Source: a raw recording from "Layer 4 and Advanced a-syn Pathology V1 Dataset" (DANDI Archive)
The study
Alpha-synuclein preformed fibrils, which seed Lewy-like aggregates, were injected into mouse primary visual cortex (V1), and neuronal calcium was imaged there in vivo months later. Controls cannot be told apart in the files.

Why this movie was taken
The collection follows layer 4 activity 3-6 months after injection, in spontaneous and visual stimulation runs. This is a spontaneous run at 6 months in live Scnn1a-Cre:GCaMP8s mouse 1159; whether it received fibrils is not stated. Two-photon imaging of GCaMP8s, mainly in layer 4 excitatory neurons; it brightens when they fire and does not label aggregates. Left: fluorescence, fixed contrast. Right: same field, dF/F above each pixel's 30th percentile in this clip, black 0% to white +89%; fine speckle is noise, embossed edges are tissue motion. Clip 0-59.6 s, 150 frames, about 0.4 s apart, each averaging 4 raw frames (10 Hz), so brief events are blurred; it is an excerpt (raw frames 1644-2243 of 3000). Frames rigidly aligned (shifts up to 2 px), smoothed; bleaching not corrected. No scale; the picture may be rotated or mirrored. No stimulus times are given.

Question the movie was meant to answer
Which cells, if any, change in calcium signal during spontaneous activity, when, how often, and do they change together or separately?

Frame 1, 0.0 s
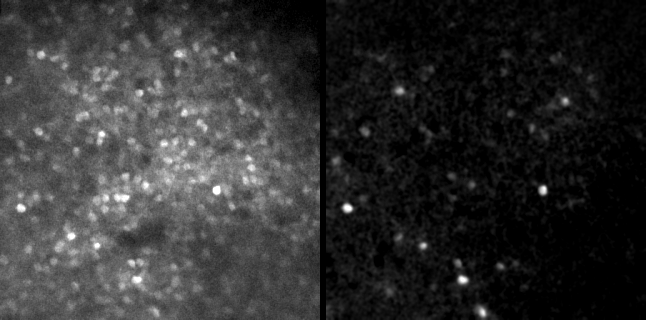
The field holds a dense population of neurons in mouse primary visual cortex, mostly layer 4 excitatory cells, whose GCaMP8s brightens when spikes let calcium in through voltage-gated channels. Layer 4 is known to receive visual input from the thalamus, amplify it through local recurrent excitation and pass it on, largely to layer 2/3, while inhibitory interneurons, which this Cre line should leave mostly unlabelled, restrain it. The unlabelled gap among the lower somata is probably a blood vessel. With no stimulus shown, activity should come from ongoing thalamic and cortical drive and behavioural state. The run asks which cells fire and whether they fire together; fibril-seeded pathology could alter that, but this mouse's treatment is unknown and GCaMP does not reveal aggregates.

At this moment activity is sparse. About four or five scattered somata stand far above their own baselines, several others are weakly raised, and most labelled cells are near rest. Several brightly fluorescent cells, including a cluster above the gap, show little dF/F, so their brightness probably reflects expression or resting calcium rather than current firing. The active cells were already elevated when the excerpt began, so one frame cannot say whether they started together.

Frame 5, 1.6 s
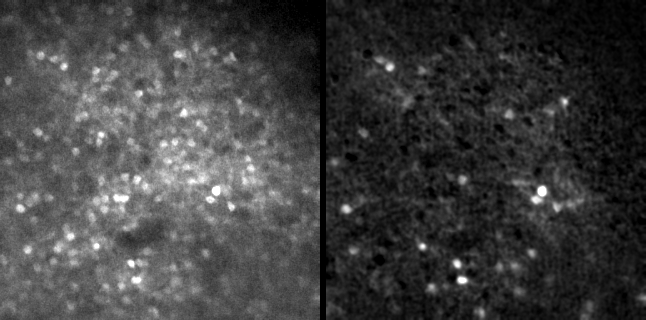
The network is moving from sparse firing to broader recruitment, with cells joining in steps rather than all at once. Beside the strongly active neuron right of the vessel gap, which itself brightens further, one neighbour flares at 1.2 s and a second, almost touching it, appears only by 1.6 s. Cells in the upper left and upper middle and one beside the active soma below the gap also rise over 1.2-1.6 s. Meanwhile, the active cell left of the upper cluster and the lowest one fade, probably as firing stops and calcium is cleared.

Diffuse signal also rises between somata, most clearly around the strongly active cell, suggesting growing activity in intermingled dendrites and axons. Shared thalamic or recurrent input could explain this. However, tissue motion begins near 0.8 s, so some weak changes may be focus shifts. If the mouse moved, arousal may also have contributed: in V1 layers 2/3 and 4, running raised excitatory activity during visual stimulation but largely not in darkness [PMC5030095]. Behaviour and lighting are not shown.

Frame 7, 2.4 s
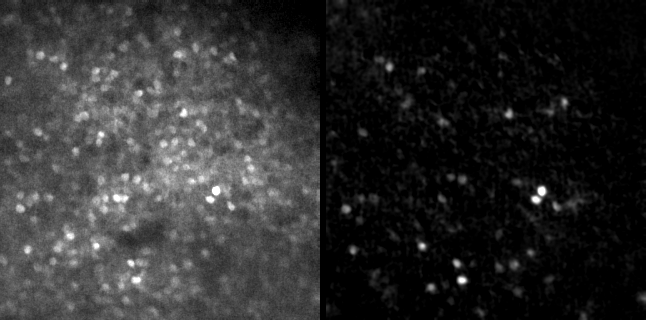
The network is separating into a fading shared component and persistent activity in individual cells. Diffuse signal between somata falls across the field, modestly by 2.0 s and sharply by 2.4 s, as would happen if the broad dendritic and axonal activity stopped and calcium was cleared. Such a uniform drop could also partly reflect tissue returning to its earlier focal depth, so the size of the earlier shared rise remains uncertain.

Against that fall, the soma touching the strongly active neuron brightens by 2.0 s and stays high, so it is probably still firing. The strong neuron remains near the top of the display range, where further changes would be hidden. A cell in the upper middle of the field, already weakly raised at 1.6 s, strengthens a little through 2.4 s, while the upper-left cell and the far-left one decline. Adjacent neurons therefore overlap in activity with different onsets; shared input or a direct connection are both possible, but neither is shown.

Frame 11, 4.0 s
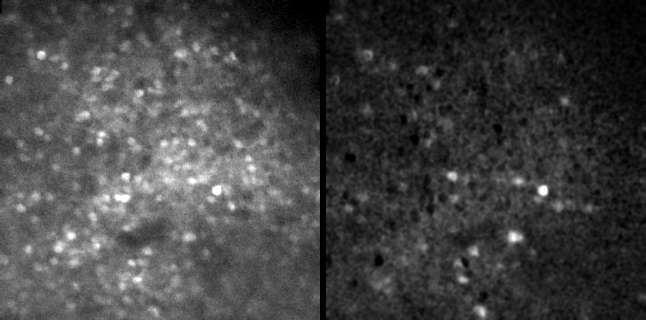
The active set is turning over while diffuse signal returns. The soma touching the strongly active neuron fades stepwise from 2.8 s and is nearly gone by 4.0 s, consistent with firing having stopped and calcium being pumped out. Its partner stays at the display ceiling, so their overlap was temporary. The upper-middle cell is lost by 3.2 s. Meanwhile, a cell up and left of the vessel gap rises from 3.2 s, peaks at 3.6 s and starts to fall, a plausible brief burst. Another near the lower edge also climbs from 3.2 s and stays up.

Diffuse signal bottoms out at 2.8 s, then rises across the tissue through 4.0 s, perhaps from renewed activity in intermingled processes. Yet some somata drop below baseline as their surroundings brighten, and somata look softer at 4.0 s, suggesting a focal shift. The cell that appears abruptly right of the gap at 4.0 s, and others new with it, may therefore have moved into focus rather than fired.

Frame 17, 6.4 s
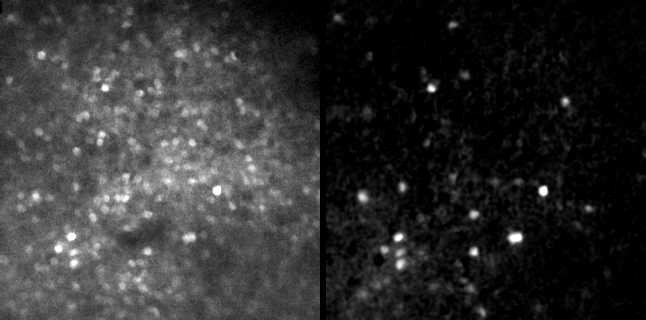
The network is recruiting a new, partly clustered set of neurons in steps. Lower left of the vessel gap, a tight group of somata is faint at 4.4 s and clearly raised by 4.8 s, as is a cell farther left, and most stay up. Their close onsets suggest shared input or local recurrent excitation, though neither can be resolved here. Other cells join separately: an upper-right neuron, raised since the start and weakest near 4.4 s, strengthens again by 5.2 s, one above the gap climbs over 5.6-6.0 s, and an upper-left neuron switches on over 5.6-6.0 s. The lower-edge cell brightens once more around 5.2 s before declining, and the one up and left of the gap declines.

The signal right of the gap, which I suspected was a focus shift, reaches the display ceiling at 4.4 s and stays there, so sustained firing, perhaps in two touching cells, is now more likely.

Diffuse signal drops sharply at 6.4 s while these somata remain bright. Broad activity in processes probably subsided, although a small depth change could contribute; somatic firing evidently need not follow the shared signal.

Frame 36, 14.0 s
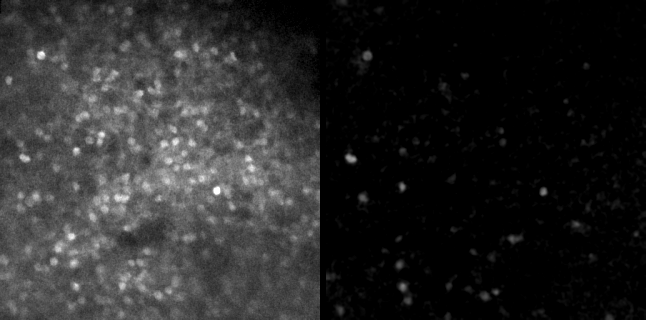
The network is winding down from the clustered recruitment of the previous seconds, and activity then passes to a few other cells. The group lower left of the vessel gap dims together from 7.6 s and is mostly faint by 11.6 s; the signal right of the gap and the strongly active neuron also decline, bringing both below the display ceiling. GCaMP8s is known to decay in well under a second to about a second after brief firing, so this fade probably reflects spike rates tapering, perhaps as shared drive waned or adaptation built up.

A far-left cell appears by 9.6 s, weakens and returns at 13.6 s, plausibly two bursts. An upper-left neuron and several cells below the gap are active at 14.0 s, without most of the earlier cluster.

Diffuse signal rises from 12.4 s, most strongly in the lower field, peaks at 12.8 s and is gone by 14.0 s. Most labelled somata brighten with it and keep their contrast, so activity in local processes probably contributes. Small sideways tissue movements over 12.8-14.0 s may distort some cells. The left-middle cell's 12.8 s peak may be inflated, although it stays raised afterward.

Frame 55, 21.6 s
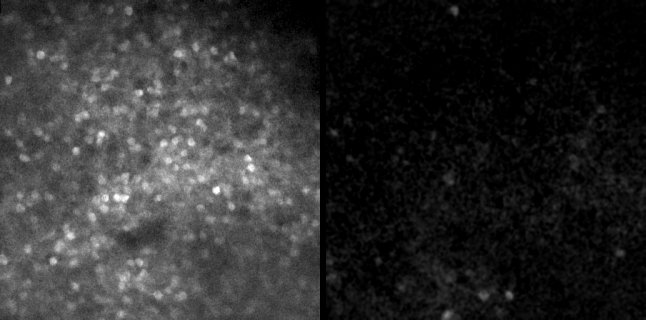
The network settles into a quieter state, with activity confined to a few cells that fire on separate schedules. The upper-left neuron is back near baseline by 15.2 s, and the strongly active neuron right of the vessel gap declines until it is lost by 17.6 s. That neuron still looks bright in raw fluorescence, so brightness alone does not show current firing.

The far-left cell fades by 16.0 s, jumps again at 17.2 s, then weakens unevenly and is nearly gone by 21.6 s. This is probably a third burst, and it occurs without a matching strong rise elsewhere, so cell-specific input or excitability is more likely than a population-wide drive. Near the lower edge, a few neurons become clearer around 19.2-20.4 s and remain raised, as does one at far right.

Diffuse signal sinks to its lowest level at 16.0 s, when almost no soma is active, rises across the field at 16.8 s, and rises again at 19.2 s, mainly on the right, without large-scale somatic recruitment. Labelled somata brighten with the tissue around them rather than blurring, so activity in local processes is the likelier explanation.

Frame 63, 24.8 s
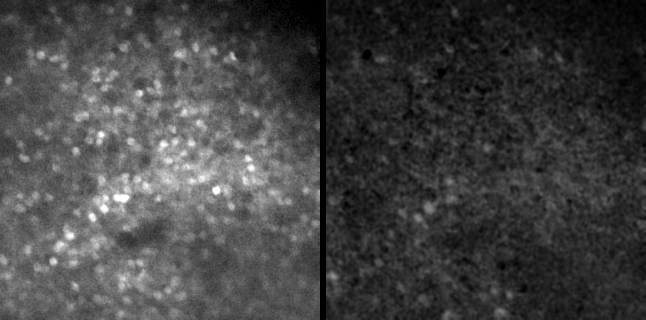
The network mostly stays quiet, but scattered neurons fire briefly in near-synchrony. By 22.8 s, cells far apart at upper left, upper middle and upper right of the upper middle, plus one lower left of the vessel gap, stand out together. Most fade sharply by 23.2 s and are weak at 23.6 s, consistent with short spike bursts followed by normal GCaMP8s decay. A common input is plausible, but chance overlap cannot be excluded from one episode.

Other neurons keep their own schedules. Two cells up and left of the gap are already raised by 22.8 s and persist through 24.4 s, while those near the lower edge stay active and one there strengthens at 24.4 s.

Diffuse signal starts rising in the middle and right of the field at 24.4 s and spreads across it at 24.8 s without broad somatic recruitment. Nearly all labelled somata gain raw fluorescence with it and keep their contrast, so a shared rise in activity of local processes is likelier than a loss of focus. The few somata that look dark are cells resting below their clip baseline, seen against a brighter surround.

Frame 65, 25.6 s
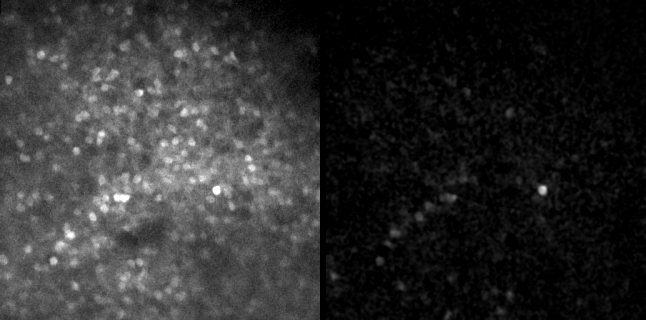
One neuron right of the vessel gap fires again while the shared signal collapses. This is probably the strongly active cell that went quiet by 17.6 s. It is indistinguishable from its surroundings in dF/F at 24.8 s, stands out by 25.2 s and is stronger still at 25.6 s, consistent with a spike burst continuing to load calcium. Two weaker spots near it at 25.2 s are almost gone by 25.6 s, so any local co-activation was brief.

A row of neurons left and lower left of the gap is weakly raised: some were already up at 24.8 s, and others join at 25.2 s. Shared input to part of the earlier cluster is possible, but these small changes could include slight tissue movement. Lower-edge cells fade.

Diffuse signal falls in two steps while the contrast of labelled somata stays almost constant. That favours reduced activity in local processes over a return in depth, which should have sharpened the cells. The strong neuron's rise against that fall favours cell-specific drive.

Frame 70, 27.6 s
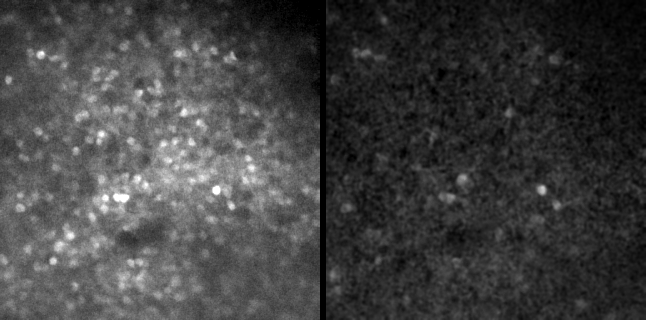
The strong neuron right of the vessel gap keeps firing through a lull in the network, and new cells then join as shared signal returns. It stays bright throughout, dimming only slightly after 26.4 s. GCaMP8s would be expected to decay well within these two seconds after a single burst, so spiking probably continued.

Most of the weakly raised row left and lower left of the gap fades by 26.8 s as diffuse signal reaches its minimum, so much of that group's rise was either brief or part of the shared component. A touching pair within it survives the low point, making real, modest firing there more likely. An upper-right cell rises briefly at 26.4 s, and an upper-middle one strengthens at 27.2 s.

Diffuse signal returns from 27.2 s. At 27.6 s a soma beside the pair and a neighbour of the strong neuron stand out, along with an upper-left group. They exceed their surroundings, so firing is plausible. Fine threadlike signals appear too, while labelled somata keep their contrast, which fits active dendrites and axons better than a depth shift.

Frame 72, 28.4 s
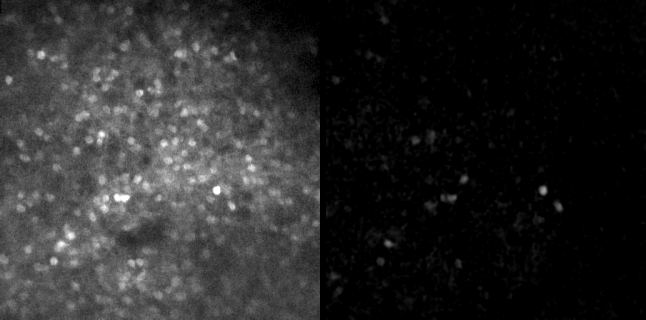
The network loses its shared signal again, while a small set of neurons keeps firing on both sides of the vessel gap. The strong neuron and its neighbour both brighten by 28.0 s, the neighbour more clearly, and both remain raised at 28.4 s while the surrounding signal falls. Real firing in the neighbour is therefore now likelier. Their activity overlaps, but the strong cell began seconds earlier, so common input need not explain its onset.

The touching pair left of the gap also strengthens, then dims. A cell beside it, one in the lower-left group, one below the gap and two farther up on the left emerge by 28.0 s and persist, suggesting partial co-recruitment. A dark edge beside the cell below the gap means tissue motion could account for some of its rise.

The upper-left group and upper-middle cell fade with the diffuse signal, so my suggestion that they fired at 27.6 s is weaker. Labelled somata do not sharpen during the drop, which comes mostly after 28.0 s, so less activity in local processes explains it better than a focus shift.

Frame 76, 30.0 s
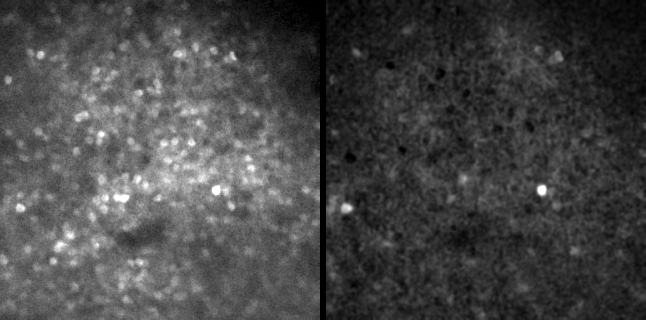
The network thins to one persistent neuron, which fires harder just before the shared signal surges. From 28.4 to 29.2 s, the strong neuron's neighbour, the pair left of the vessel gap and the cell beside it all fade, as expected if their spiking tapered. The strong neuron barely dims, then brightens clearly at 29.6 s and reaches the display ceiling at 30.0 s. Its 29.6 s step comes while most somata stay quiet and the diffuse signal is only slightly raised, so renewed spiking is more likely than refocusing.

At 30.0 s the diffuse signal jumps by about 16% of raw fluorescence, and nearly every labelled soma brightens with it without losing contrast. Broad activity in dendrites and axons, or out of focus, is therefore likelier than a depth shift; arousal could drive it. A few somata in the upper and left parts look dark only because they rest below their clip baseline and show against the brighter surround. A far-left cell, barely detectable at 29.6 s, becomes very bright, far beyond the shared rise, so it probably fires a burst. The weaker upper-right rise could be brief firing or shared signal.

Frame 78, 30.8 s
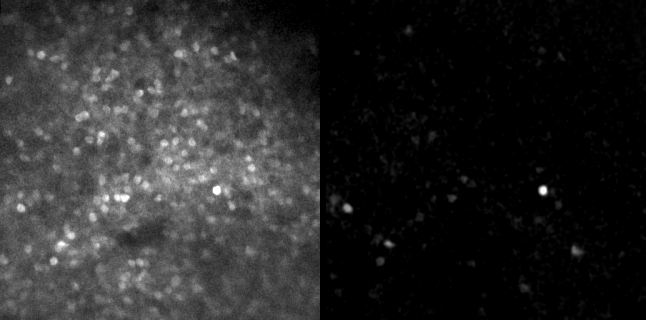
The shared signal collapses within 0.8 s, leaving a few neurons whose activity is independent of it. Diffuse signal drops by 30.4 s and reaches the display floor by 30.8 s, and raw fluorescence falls in nearly all labelled somata too, without sharpening them. Activity in local processes has therefore probably subsided; a return in depth should have restored contrast. Because 0% is the floor, below-baseline somata could no longer stand out here.

The strong neuron stays at the display ceiling, consistent with continued spiking. The far-left cell is brightest at 30.4 s and only partly dimmed at 30.8 s, outlasting the shared signal as a real burst should. The upper-right cell fades over the same 0.8 s, so a very brief burst and shared signal are both possible.

A neuron below and right of the strong one, faint at 30.0 s, stands out by 30.4 s and persists. Another in the lower-left group strengthens with it, but was already weakly raised during the previous two seconds, and a fainter neighbour of it is visible at 30.8 s. Their overlap could reflect shared input, but their onsets differ.

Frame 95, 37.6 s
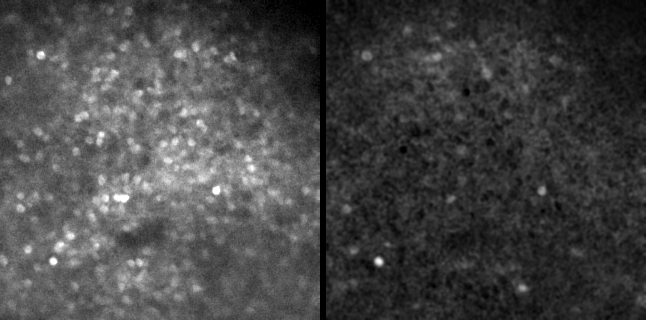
The network passes activity from one neuron to another, with long bursts at staggered times. The strong neuron right of the vessel gap declines steadily from the ceiling and is only modestly raised by 37.6 s, too slow for GCaMP8s decay alone, so its spike rate probably tapered, perhaps through adaptation or waning input. The far-left cell dims by 31.6 s, then brightens again from 32.0 s to a peak near 33 s, so it probably fired another burst. A lower-edge neuron climbs by 32.0 s, peaks around 34.8 s and fades.

A lower-left neuron, weakly raised until 34.4 s, jumps at 34.8 s and is at the display ceiling from 35.2 to 37.2 s. One neighbour rises again with it, more weakly, so local shared drive is possible.

Diffuse signal comes and goes without tracking these bursts. At 37.2 s it rises in the upper field alone and by 37.6 s it covers the tissue, and labelled somata brighten with it and keep their contrast. Activity spreading through local processes fits this better than a depth shift, which need not start in one region. The upper-left rises within it remain uncertain.

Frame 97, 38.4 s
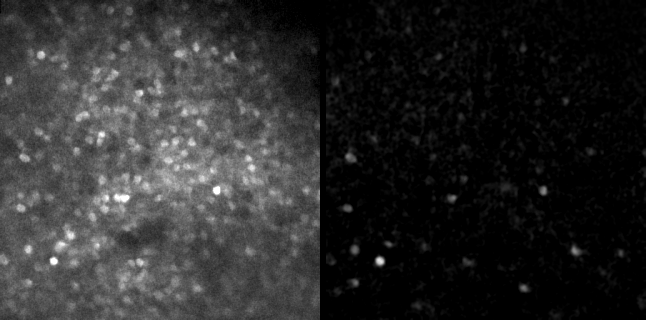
The shared signal collapses, exposing a scattered set of neurons that stays active without it. Diffuse signal falls by 38.0 s and is near the floor by 38.4 s, and labelled somata dim with it without gaining contrast. Activity in local processes has therefore probably subsided, rather than the tissue returning to focus. The uncertain upper-left rises mostly disappear with it, so they were probably shared signal or brief events rather than sustained bursts.

The lower-left neuron remains very bright, consistent with continued spiking, and the strong neuron right of the vessel gap holds a modest rise. A far-left cell, not distinct at 37.6 s, appears by 38.0 s and persists, as do one below and right of the strong neuron and one in the bright cluster above the gap. Common input is plausible, although the last two were already faintly raised. Another cell just above that cluster flashes at 38.0 s and largely fades, probably a brief burst, though a small sideways shift at this time leaves some doubt.

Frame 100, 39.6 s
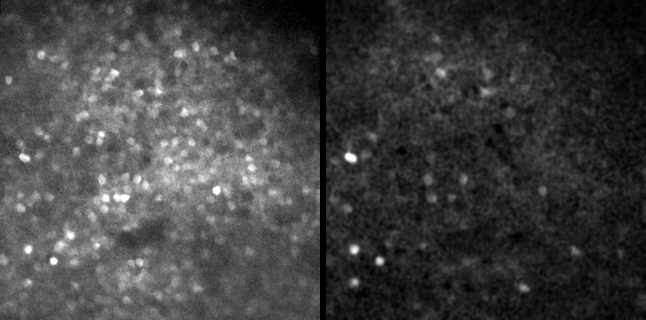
The network shifts its strongest activity to the left side before the shared signal returns. A far-left neuron, moderately raised since 38.0 s, brightens at 39.2 s and reaches the display ceiling at 39.6 s. A lower-left neuron also strengthens by 39.2 s, while diffuse signal is still near the floor, so renewed spiking is likelier than refocusing. A short thread above the far-left soma at 39.2-39.6 s may be one of its dendrites filling with calcium.

The previously dominant lower-left neuron dims gradually, and the strong neuron right of the vessel gap and the one below and right of it weaken, probably as their firing tapers. Neighbouring lower-left cells thus overlap but move in opposite directions, which argues against a single common drive.

Diffuse signal is lowest at 38.8 s and surges at 39.6 s. Every labelled soma gains raw fluorescence with it and contrast is kept, so broad activity in local processes is likelier than a depth shift; the few dark spots are cells resting below their clip baseline. An upper-left cell was already faint at 39.2 s, making firing plausible; the new rises above the gap remain uncertain.

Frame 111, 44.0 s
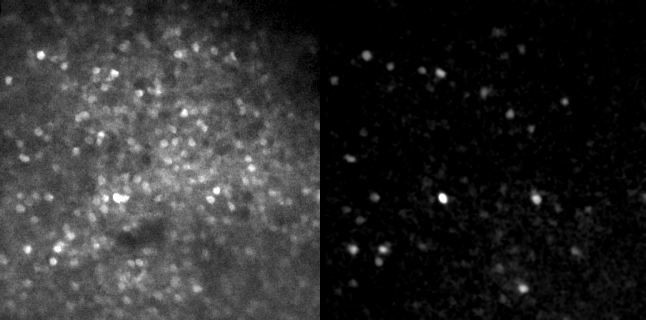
The network hands activity from the left side to a wider, scattered set of neurons. The far-left neuron dims after 41.2 s and is faint by 44.0 s, probably as its spiking tapered. A cell above it at the field's edge switches on at 40.0 s, is brightest at 40.8-41.2 s and then decays, consistent with a burst. An upper-middle and an upper-right cell also flash at 40.0-40.4 s; the upper-right one is mostly gone by 41.2 s.

One soma in the bright cluster above the vessel gap goes from rest at 41.2 s to the display ceiling by 42.4 s and stays there, so this highly fluorescent cell can fire strongly. A lower-edge neuron rises with it, then declines slightly. Upper-left cells and another lower-left one join over 41.6-43.6 s, and the soma touching the strong neuron stands out from 43.6 s without strong activity in that partner.

Diffuse signal peaks at 40.4 s, returns with clear tissue motion and softer somata at 42.4 s and reaches the floor at 44.0 s. Many somata survive this collapse, favouring partly overlapping firing, although sharper focus may inflate the weaker ones.

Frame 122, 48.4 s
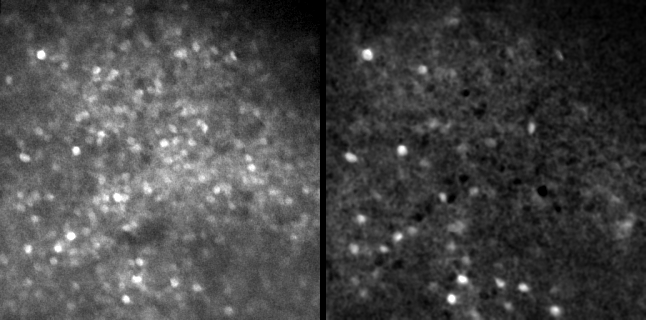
The network shifts from scattered overlap to staggered bursts concentrated below the vessel gap and on the left. Many upper cells active at 44.0 s fade by 45.6 s, though two at upper left persist into 46.4 s, and the soma touching the strong neuron halves by 44.4 s and lingers before weakening at 46.8 s. The highly fluorescent cluster cell stays bright through 47.6 s, indicating sustained firing, then drops at 48.0-48.4 s.

A left-side neuron emerges at 44.8 s and strengthens unevenly. A lower-edge one appears at 45.6 s and is at the display ceiling by 46.0-46.4 s, keeping that level while diffuse signal falls to a minimum at 46.8 s, so cell-specific spiking is likely. At 47.6 s a neuron below the gap jumps towards the ceiling, and far-left and lower-left cells rise with it; shared input is possible.

Diffuse signal then surges by 48.4 s after a small tissue movement, and an upper-left cell brightens abruptly. Labelled somata mostly brighten with the surge and keep contrast, so activity in processes probably contributes. The strong neuron looks dark because its quiet level lies below a baseline raised by its earlier long firing.

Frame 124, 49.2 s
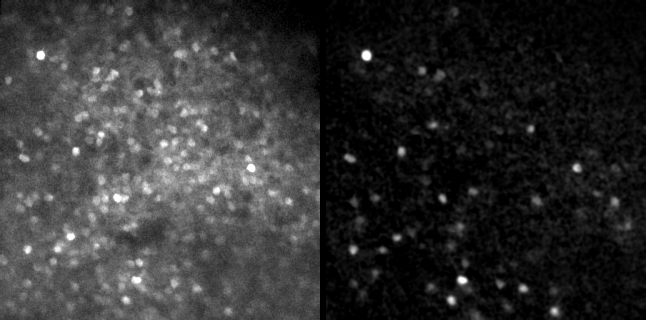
The network reaches its broadest somatic co-activity of the clip so far as the shared signal collapses again: around 48.8 s many separate neurons, from upper left to lower edge, are raised together. The upper-left cell, whose brightening began during the surge, climbs further as diffuse signal eases at 48.8 s and nears the floor at 49.2 s, so it is firing a real, sustained burst.

To the right of the usually strong neuron, another cell goes from indistinct at 48.4 s to faint at 48.8 s and clearly raised by 49.2 s, with a brighter soma in raw fluorescence. Its stepwise rise against the falling background favours new spiking. A far-right cell follows a similar but weaker course, so shared input is possible. The strong neuron stays quiet; it merely stops looking dark once its surround reaches the display floor.

The neuron below the vessel gap brightens slightly, while the left-side cell and the lower-edge ones dim by differing amounts, probably through tapering firing plus loss of the shared component. Such overlap fits a shared drive or aroused state, but individual cells still start and stop at different times.

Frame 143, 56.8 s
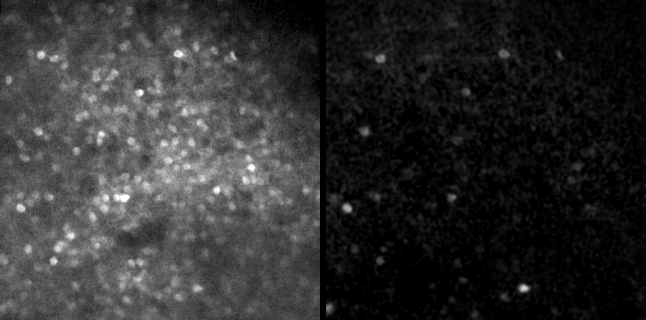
The network thins out as the bursts below the vessel gap and on the left end one after another, leaving a few neurons with sustained activity. The right-hand cell that rose at 49.2 s is lost by 50.4 s, so any burst was brief. The left-side neuron reaches the ceiling at 50.4-51.6 s, even as diffuse signal collapses, then is gone by 54.4 s. A lower-left neuron flares at 51.2 s. The upper-left neuron and the one below the gap decline over several seconds, too slowly for GCaMP8s decay alone, so their spike rates probably tapered.

A far-left neuron emerges at 52.4-52.8 s, strengthens by 54.4 s and remains bright with a lower-edge cell, consistent with continued firing. A neuron beside the fading upper-left one also becomes clearer, a staggered handover that need not mean they are connected.

Diffuse signal returns on the left by 52.4 s while the right stays at the floor, covers the whole field at 54.0-54.4 s, then is again strongest on the left at 55.6-56.0 s. Labelled somata brighten with these rises and keep their contrast, so uneven activity in local processes is the likelier cause, with small tissue movements near 50.0 and 54.4 s adding to it.

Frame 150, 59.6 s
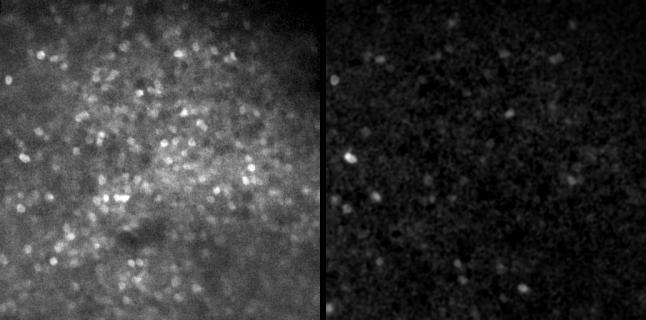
The network hands its strongest activity from one far-left neuron to another above it. The first dims over 57.6-58.8 s and stays only weakly raised, while the lower-edge neuron declines gradually, as expected if both spike rates tapered. The second is the far-left cell that also fired around 14, 17.6 and 39.6 s; it is faint at 58.8 s, clear by 59.2 s and strongest at 59.6 s as diffuse signal falls, so a real burst is likely. A left-edge cell higher up brightens in parallel, more weakly, so shared input is possible. Another left-side cell flares at 57.2-57.6 s and stays raised.

Diffuse signal rises mainly on the left at 57.2-57.6 s, collapses by 58.4 s and returns more widely at 59.2 s. The tissue hardly moves and labelled somata brighten with both rises, so activity in local processes is the likelier cause; the strong neuron only looks dark because it is quiet against a brighter surround. One upper-middle flash largely follows this cycle, but the cell above the cluster stays bright through the collapse, favouring firing.

The excerpt thus ends with staggered, partly overlapping bursts in individual neurons, fewer together than around 49 s. It cannot show whether pathology shaped this pattern.

